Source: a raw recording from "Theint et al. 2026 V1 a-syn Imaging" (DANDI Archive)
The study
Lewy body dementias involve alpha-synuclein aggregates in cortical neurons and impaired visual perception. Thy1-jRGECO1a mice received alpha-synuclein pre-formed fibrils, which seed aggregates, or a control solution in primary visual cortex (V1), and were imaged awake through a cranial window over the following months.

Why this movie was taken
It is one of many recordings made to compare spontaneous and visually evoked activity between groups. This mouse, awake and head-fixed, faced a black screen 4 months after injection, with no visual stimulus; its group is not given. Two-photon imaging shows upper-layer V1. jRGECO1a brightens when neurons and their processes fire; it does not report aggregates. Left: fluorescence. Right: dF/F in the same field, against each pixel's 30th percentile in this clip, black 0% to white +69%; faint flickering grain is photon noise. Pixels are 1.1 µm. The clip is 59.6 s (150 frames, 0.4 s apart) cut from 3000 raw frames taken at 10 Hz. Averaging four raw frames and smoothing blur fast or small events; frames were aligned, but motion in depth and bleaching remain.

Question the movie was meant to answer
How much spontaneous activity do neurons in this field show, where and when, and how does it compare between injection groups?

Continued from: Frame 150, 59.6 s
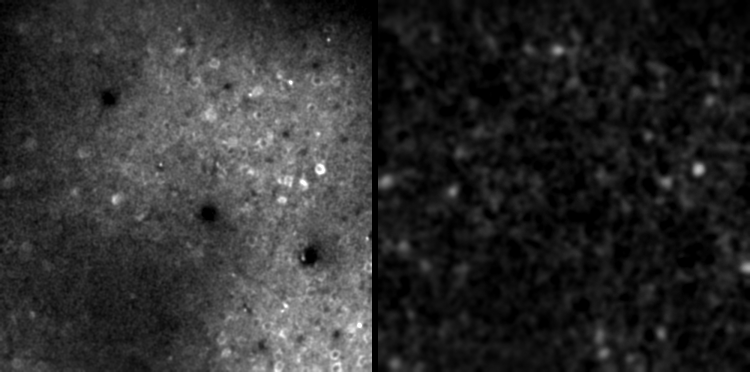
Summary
Upper-layer V1 neurons sum recurrent, feedback and arousal-related input. When they spike, calcium entry brightens jRGECO1a, which fades within a few tenths of a second as calcium is cleared (half-decay 0.11-0.18 s in Thy1-jRGECO1a V1, PMC6181368); neuropil reports pooled dendritic and axonal activity. Here the network fired in sparse, staggered bursts, typically about three clearly active somata at a time. A mid-right soma fired most, with long bursts at about 48.0-51.6, 54.4-56.4 and 57.6-59.6 s. A lower-right soma burst at 19.2 and 21.2 s. Two upper neurons about 115 µm apart flared together at 6.4, 8.8, 36.4 and 47.6 s, among others (trace correlation 0.57, against at most about 0.17 after shifting one trace in time), though each also fired alone.

Neuropil rose and fell together across the field every one to several seconds, from about 23% above baseline at 0.8 s to 8-11% below it at 9.2-10.0, 16.8, 24.0, 25.2 and 46.8 s. Somatic firing followed: about five somata were active when neuropil was high and fewer than one in the deep troughs (correlation 0.67). Resting rings, small dark gaps and steady bright specks largely kept their contrast through the falls, and rings stood out less when neuropil was bright. The swings are therefore probably real shared activity, with depth shifts at most a minor contribution. Coherent neuropil fluctuations over at least 200 µm are known in mouse V1 (PMC5519560).

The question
The movie answers this in part. Spontaneous activity is present but sparse, most often on the right, where more labelled somata are visible, so location partly reflects labelling and depth. Its timing is organised by field-wide rises and pauses, with individual bursts staggered inside them. Rates cannot be read reliably: averaging blurs brief events, the 30th-percentile baseline includes firing in busy cells, and strong bursts exceed the display range. Another, soma-poor field of the same mouse, also before a black screen at 4 months, shows almost no somatic firing and smaller neuropil swings, so field and depth alone change the answer. The group comparison is not answered, since this is one animal of unknown group. For context, fibril seeding from the striatum raised spontaneous activity in somatosensory cortex after nine months (PMC8643497).

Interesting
1. A few neurons burst repeatedly while many visible rings rarely rose. This could reflect a skewed distribution of excitability or input, as reported in auditory cortex (PMC5603709). I am confident of the repeats, less so of the skew. Traces over longer sessions, with targeted patch recording, would test it.

2. Most firing follows the shared neuropil signal, yet some cells burst when it is near baseline, such as two right-hand somata at 37.2 s. Neurons may differ in their coupling to the population, as the "choristers" and "soloists" described in monkey visual cortex do (PMC13171287), and the upper pair may share input. I am moderately confident. Correlating each soma with neuropil over longer recordings, with running and pupil size and a calcium-independent reference fluorophore, would test this and settle any residual motion.

3. One filled cell between the central and right-hand vessels stayed bright with little dF/F change. It could have high expression, sustained high calcium or poor health, or hold jRGECO1a trapped in lysosomes, which is bright and unresponsive in this sensor (PMC4846379). I am unsure which. A z-stack, repeated imaging, and matched histology for lysosomes, nuclear sensor, cell damage and phosphorylated alpha-synuclein would help.

